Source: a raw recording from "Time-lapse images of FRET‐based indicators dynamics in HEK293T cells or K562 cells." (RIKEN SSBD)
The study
Clustered protocadherins are cell-surface adhesion proteins involved in neuronal self-recognition. The authors test FRET indicators of their binding between cells, comparing original with optimized linkers and matched with mismatched pairs.

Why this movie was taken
It is one of several acceptor-photobleaching recordings of a mismatched pair. Two separately transfected live HEK293T populations were mixed and imaged 24 h later: one expresses a mouse γB2γA3 chimera (γB2 with EC2-EC3 from γA3) with donor mTurquoise2 in EC1, the other γB2 with acceptor Venus in EC5. Both lack the intracellular domain and have optimized linkers. Both panels show the same 27.6 x 7.2 µm field: top, cyan, donor (405 nm excitation); bottom, yellow, directly excited acceptor (515 nm), not a FRET channel. Single confocal plane, 60 frames about 1.03 s apart, 0 to 60.9 s. Between frames 10 (9.4 s) and 11 (10.5 s), a 515 nm pulse was aimed at an undrawn 2.8 µm circle, about 18% from the left and 54% from the top of each panel. Donor brightening there would indicate FRET. Images are smoothed and enlarged, with separate fixed contrast and no drift or fading correction; the brightest pixels saturate in both channels.

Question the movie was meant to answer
Does bleaching Venus at this contact change donor brightness in the bleached spot, and how do both signals behave over the minute?

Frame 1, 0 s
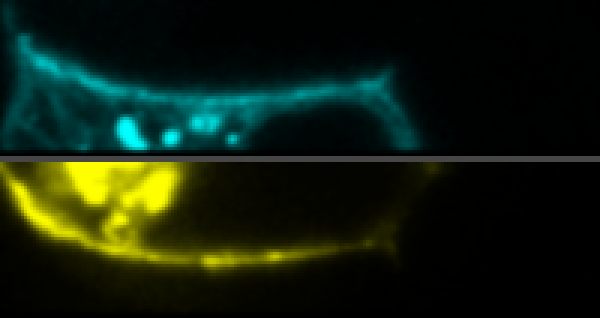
Two HEK293T cells press against each other, each displaying one half of a protocadherin pair. Clustered protocadherins are known from structural work to bind between cells in antiparallel fashion through EC1-EC4, with EC2-EC3 carrying much of the partner specificity (PMC5001838). A matched pair should therefore bring donor mTurquoise2 in EC1 of one molecule close to acceptor Venus in EC5 of its partner. Here the chimera's EC2-EC3 comes from γA3, so stable binding to γB2 is not expected. Bleaching Venus tests this: if donor energy were passing to Venus, losing Venus would brighten mTurquoise2.

Before the pulse, both proteins have reached the surface, since donor and acceptor outline the same curved boundary. That shows apposed membranes, not binding: the cleft is far below optical resolution. The donor on the short stretch of membrane leaving the contact's far end is about half as bright as along the contact, but it forms a broader band there, so a tilted membrane could explain the difference without enrichment by binding. Venus is uneven along the contact, strongest toward the bleach site's side.

Each cell also holds protein inside, donor in rounded bodies near the contact and Venus in large saturated compartments on the other side of it, probably secretory or endolysosomal. The bleach circle should cover the contact plus some of this internal Venus, so only donor at the membrane bears on adhesion.

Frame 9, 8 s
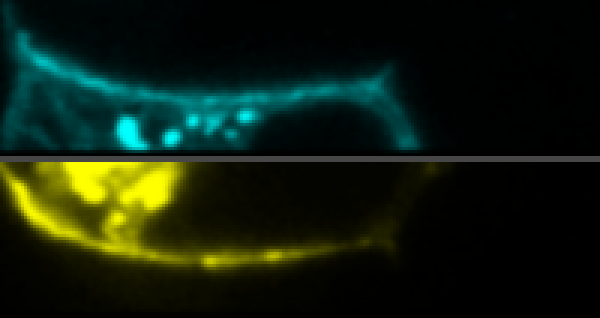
Before the pulse, the contact holds steady while the donor cell's internal traffic keeps moving. Donor and Venus both keep their outlines along the apposed membranes, and donor at the bleach site varies by only 1-2%, which gives a stable pre-bleach baseline. Venus on the contact dims by about 5-10% over these 8 s, probably from repeated excitation.

Two Venus-rich patches farther along the contact stay in place, so they are probably lasting clusters or membrane folds. Opposite the nearer patch the donor cell also shows a small, steady spot on its membrane; the farther patch has none. The paired spot could be a fold shared by both membranes or a local joint accumulation, and brightness alone cannot tell.

Inside the donor cell, two touching bodies separate within about 3 s, while another appears beside them and brightens as a smaller neighbour dims. A donor focus also flashes at the contact's far corner at 3 and 6 s. Such vesicles usually move along microtubules, but drifting into or out of the focal plane would look the same. The largest donor body barely moves. This traffic lies outside the expected bleach circle, so it should not mimic donor unquenching.

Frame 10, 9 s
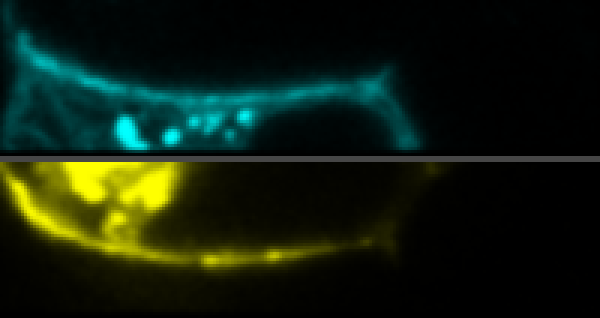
The system barely changes in this last second before the pulse. Donor and Venus keep the same distribution along the apposed membranes, and both Venus-rich patches stay in place, so this frame is the reference for judging the bleach. A steady outline does not mean the proteins are immobile: single-pass membrane proteins usually diffuse laterally, and equal exchange in and out of a region leaves its brightness unchanged. Bleaching should expose any such exchange in the Venus cell, as unbleached protein moves into the spot.

Inside the donor cell, the vesicle row keeps its order. One of the smaller bodies looks slightly dimmer and others shift by a fraction of their width, which is within ordinary jitter or focal drift. Venus in its large compartments also holds its shape, although saturation could hide modest changes there.

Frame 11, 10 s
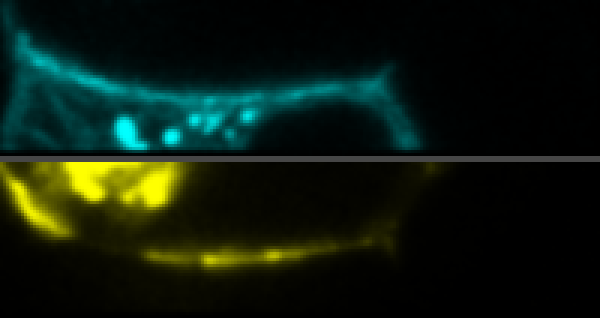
The pulse destroys Venus fluorescence on a stretch of the Venus cell's membrane about 3.8 µm long, yet the donor facing it hardly brightens. About 85% of membrane Venus signal there is lost, so any mTurquoise2 that had been passing energy to it should now be unquenched. Instead, the donor changes by only about 1-3%, close to its normal frame-to-frame scatter. Matched pairs recorded in the same way gain roughly 13-43% at this moment, so the test can detect binding and this mismatched pair shows little or none.

The protein itself probably remains in place, since only its fluorophore is lost. Both Venus-rich patches persist outside the spot, and the gap's ends are fairly distinct, so little unbleached protein has moved in yet. Inside the Venus cell, a small body and the diffuse signal near the contact also go dark, while the large compartments mostly survive, with some loss along their nearest edges.

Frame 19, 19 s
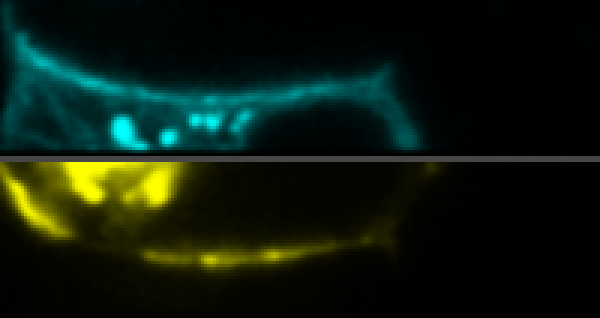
Over the 9 s after the pulse, the bleached membrane stays dark and the donor facing it shows no obvious rise, immediate or delayed. Unquenching should appear as soon as Venus is lost and last while the gap stays open, so the lasting flat donor signal strengthens the reading of little or no energy transfer in this mismatched pair.

The Venus gap keeps nearly the same length and fairly distinct ends, so γB2 is exchanging slowly along this membrane. Freely diffusing membrane proteins often spread a micrometre or more in this time. Cis association between γB2 molecules or crowding might slow them, though a mobile fraction could still be too faint to see.

Inside the Venus cell, faint diffuse signal returns between the large compartments and the contact, much of it within the first second or so, probably unbleached protein moving through ER or in small carriers. It amounts to less than a tenth of what was lost, so most internal protein here is not replaced quickly either. In the donor cell, two small bodies draw together into an elongated structure; touching, fusion and overlap cannot be distinguished here.

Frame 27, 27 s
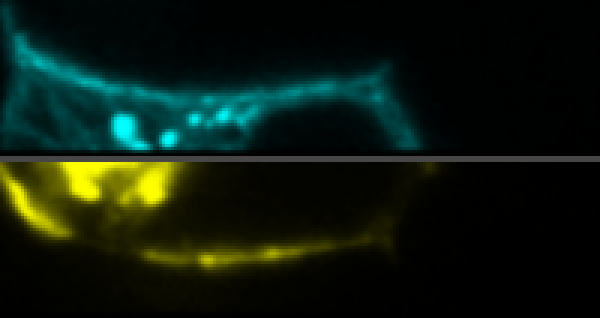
The γB2 protein still barely refills the bleached membrane 17 s after the pulse, and the mTurquoise2 chimera facing it shows no clear gain. The Venus gap keeps its 3.7-3.8 µm length, with ends that have not softened. That limits the diffusion coefficient of most surface γB2 to a few thousandths of a µm²/s, with at most about a tenth freely mobile, so most of it is effectively held in place. This immobility is not evidence of adhesion to the chimera, since the flat donor signal argues against trans binding. Non-adhesive trapping is known for E-cadherin without EC1 and its tail, about 31% of which stays immobile at junctions (PMC4728362), but here nearly all γB2 is held, so cis association or crowding may add to it. Nor is there sign of bulk delivery from the Venus-rich compartments. Venus elsewhere along the contact is by now roughly 5-12% below its level just before the pulse outside the bleached flanks, probably from repeated excitation.

In the donor cell, one of two adjacent bodies stays put while its partner moves off after about 24 s and elongates, with faint signal left between them. This could be a stretching tubule or a small carrier. The neighbouring elongated structure fades, perhaps leaving the focal plane.

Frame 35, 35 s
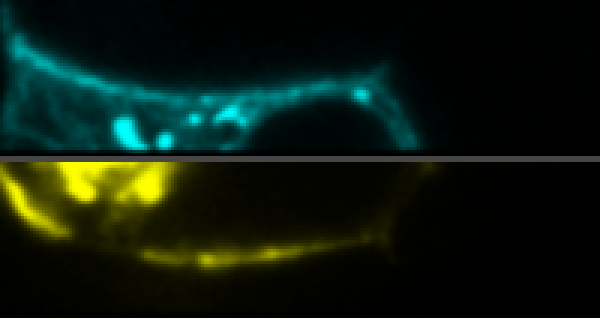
The γB2 gap remains open 25 s after the pulse, with its ends almost where they were, and the mTurquoise2 chimera facing it still shows no clear gain. This extends the evidence for little or no trans energy transfer and for slow lateral exchange of γB2. Remaining Venus along the contact fades a little further, with both patches still in place.

The donor cell's traffic is more active. A bright body appears within about a second, around 32 s, just inside the contact's far corner and then stays put. It has no Venus counterpart and lies over 10 µm from the bleach, so it is not unquenching; a carrier probably arrived quickly or entered the focal plane. Nearer the bleach, one body spreads by 32–34 s into an arc capping a small dark space, perhaps a tubule bending around an unlabelled organelle. The largest body, nearly stationary earlier, narrows and lengthens into its neighbour, by reshaping, fusion or overlap.

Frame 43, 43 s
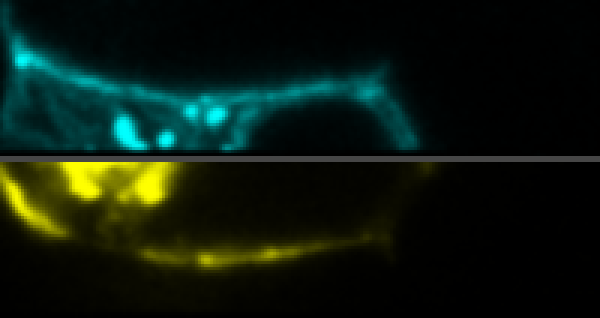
The γB2 gap stays open 33 s after the pulse, its ends still distinct, and the mTurquoise2 chimera opposite shows no clear gain. This continues to favour little trans energy transfer and very slow γB2 exchange.

The donor cell's own trafficking dominates this interval. A bright mTurquoise2 focus appears at the contact's near corner by 36 s and persists. It lies about 2 µm outside the gap, where Venus is intact, so it is not unquenching; a carrier reaching the membrane, or a fold entering focus, is more likely.

The arc-shaped organelle breaks up at about 38-39 s into an elongated body and a smaller one, which then fades. The elongated body rounds up by 42-43 s after briefly touching its neighbour, and both end nearer the membrane. A tubule dividing and retracting would fit, as would separate vesicles moving apart. The far-corner body starts to change: it shifts slightly toward the corner, dims at 40-41 s, is compact again at 42 s and is only a diffuse patch at 43 s. Dimming that reverses within a second fits a carrier moving through the focal plane, or one carrier replacing another, better than fusion with the membrane.

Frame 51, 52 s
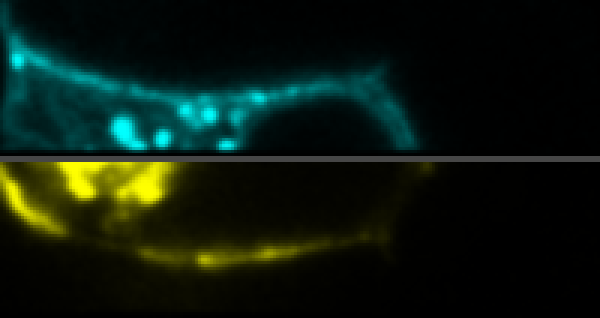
The mTurquoise2 chimera facing the gap still shows no clear gain 42 s after the pulse. The γB2 gap keeps nearly the same length and distinct ends, so little energy transfer and very slow γB2 exchange remain the best readings. Inside the Venus cell, a lobe of signal grows from the large compartments back into the bleached zone, toward the contact but not reaching it, so the compartments are reshaping or sending out protein without refilling the membrane.

The donor cell keeps moving internal protein along its edge. Signal concentrates beneath the contact at 44-45 s, and by 46 s a compact mTurquoise2 focus sits at the membrane almost 1 µm farther along, where it pauses, perhaps a docked carrier. It lies about 7 µm from the bleach, close to an older Venus patch that does not brighten, so it indicates neither unquenching nor joint recruitment.

The two bodies nearest the contact become bridged at 46-49 s, then stand apart with a faint link: a transient tubular connection or overlap, not lasting fusion. Beside the dark region, diffuse signal resolves into a small body by 51 s, while another below it brightens.

At the far corner, a compact carrier lies on the free membrane at 44 s, runs about half a micrometre farther from the contact by 45 s and is gone at 46 s; another occupies the corner at 48-50 s. Traffic there passes through rather than ending in delivery at one site.

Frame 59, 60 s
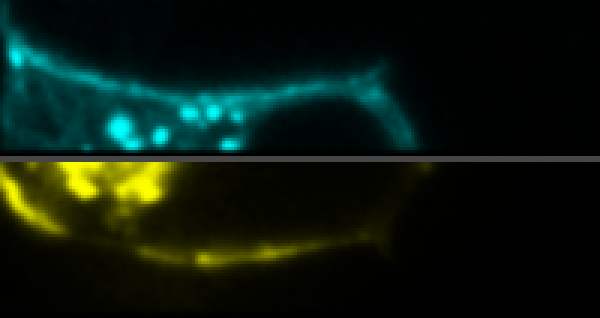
At the end of the minute, about 50 s after the pulse, the γB2 gap is still open with distinct ends and an unchanged length of 3.7 µm, and the mTurquoise2 chimera facing it shows no gain; donor along the whole contact has instead faded by roughly 10-15%. The movie therefore gives no visible sign of trans energy transfer in this mismatched pair, where matched pairs recorded in the same way brighten by 13-43%. It cannot exclude a change of a few percent or binding that leaves the fluorophores too far apart. Most surface γB2 is effectively immobile on this timescale.

In the donor cell, the faint link between the two bodies near the contact condenses into a small third body at 55 s. From 56 s it joins the left body, which lengthens toward it and ends broader, suggesting fusion or close docking.

The focus on the contact membrane creeps back about 0.5 µm toward the bleach site's side between 51 and 59 s, still compact, then gives way to diffuse signal within a second at 60 s: its cargo may have spread into the membrane, or it left focus. Another brief focus at the far corner, at 56 s, again fits passing carriers or focus changes.

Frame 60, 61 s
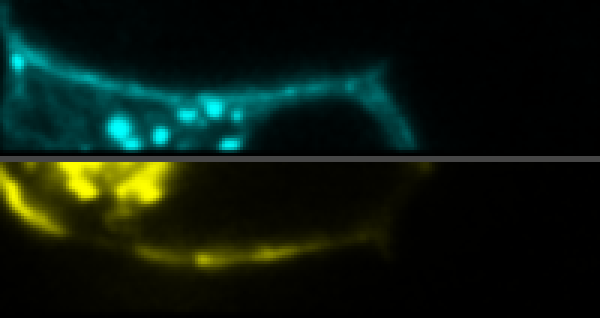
The adhesion readout does not change in this last second. The γB2 gap stays open with distinct ends about 50 s after the pulse, and the mTurquoise2 chimera facing it shows no clear gain, so the movie ends with no visible sign of trans energy transfer and with very slow γB2 exchange at the surface.

Only the donor cell's internal carriers visibly move. Of the two bodies nearest the contact, the right one shifts 0.1-0.2 µm toward the membrane and broadens, while the left one becomes smaller and slightly dimmer; faint signal remains below and between the two. Such a step is within reach of motor-driven movement or jitter. Because one body grows as the other shrinks, a focus change of the whole cell is less likely than each carrier moving or tilting on its own. The left body's shrinkage weakens my earlier suggestion of fusion, since its broader shape did not last; close docking or overlap now fits at least as well. The near-corner focus is still present.

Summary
Clustered protocadherins are known to bind between cells through antiparallel EC1-EC4 contacts. A stable γB2γA3-γB2 pair should bring mTurquoise2 near Venus, but γA3-derived EC2-EC3 mismatches γB2. From 0 to 9 s, both proteins lined the apposed membranes, with one small donor spot opposite a Venus patch, and both cells held much of their protein inside.

Between 9.4 and 10.5 s, the pulse destroyed Venus along about 3.8 µm of membrane. The facing donor changed by only 1-3% and did not rise later. The gap kept its length and sharp ends to 61 s, so most surface γB2 was effectively immobile, while diffuse Venus inside the cell regained less than a tenth of its loss. Elsewhere along the contact, Venus faded by roughly 30-40%, and membrane donor by 10-15%.

The donor cell's vesicles kept moving throughout. One organelle bent into an arc at 32-34 s and broke up at 38-39 s. A lasting focus appeared at the near corner at 36 s; another on the contact from 46 s crept back about 0.5 µm and vanished between 59 and 60 s. A carrier left the far corner along the free membrane at 44-45 s.

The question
Bleaching Venus produced little or no donor gain in the spot. The frames at 9 and 10 s are the key comparison: about 85% of the membrane Venus signal is lost, while facing mTurquoise2 changes by 1-3%, close to its normal scatter. Matched pairs from the same set gain about 13-43% at the pulse, and another mismatched recording about 4-5%, so the test works and this pair shows little or no trans energy transfer. Frames at 19, 27, 35, 43, 52 and 61 s show no delayed rise and almost no Venus refilling. A change of a few percent, or binding without close fluorophores, would still be missed.

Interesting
1. Surface γB2 stays put: the gap's ends do not soften in 50 s, which limits diffusion to a few thousandths of a µm²/s and the mobile share to about a tenth. Matched contacts do not refill either, so the immobility is not a sign of trans binding. Cis assembly, crowding or membrane corrals may cause it. The immobility is certain, the cause is not. FRAP of cis-interaction mutants, at contacts and on free membrane, would test this.

2. Venus forms two patches along the contact. The nearer faces a small donor spot and both last the minute, drifting together; the farther has no donor spot there from the start and fades with its surroundings. They could be cis clusters, shared membrane folds or nearby vesicles. I am confident they exist, but not of their nature. A membrane dye, super-resolution imaging and cis mutants would separate these.

3. Donor-rich carriers gather beneath the contact, and foci appear at its edge, brief at the far corner from the first seconds but lasting at the near one. This could be delivery, endocytosis or focus change. Movement is certain, and one carrier moved away from the contact, but the net direction of traffic is not known. Fast z-stacks, Rab markers, a pH-sensitive tag and nocodazole would test it.

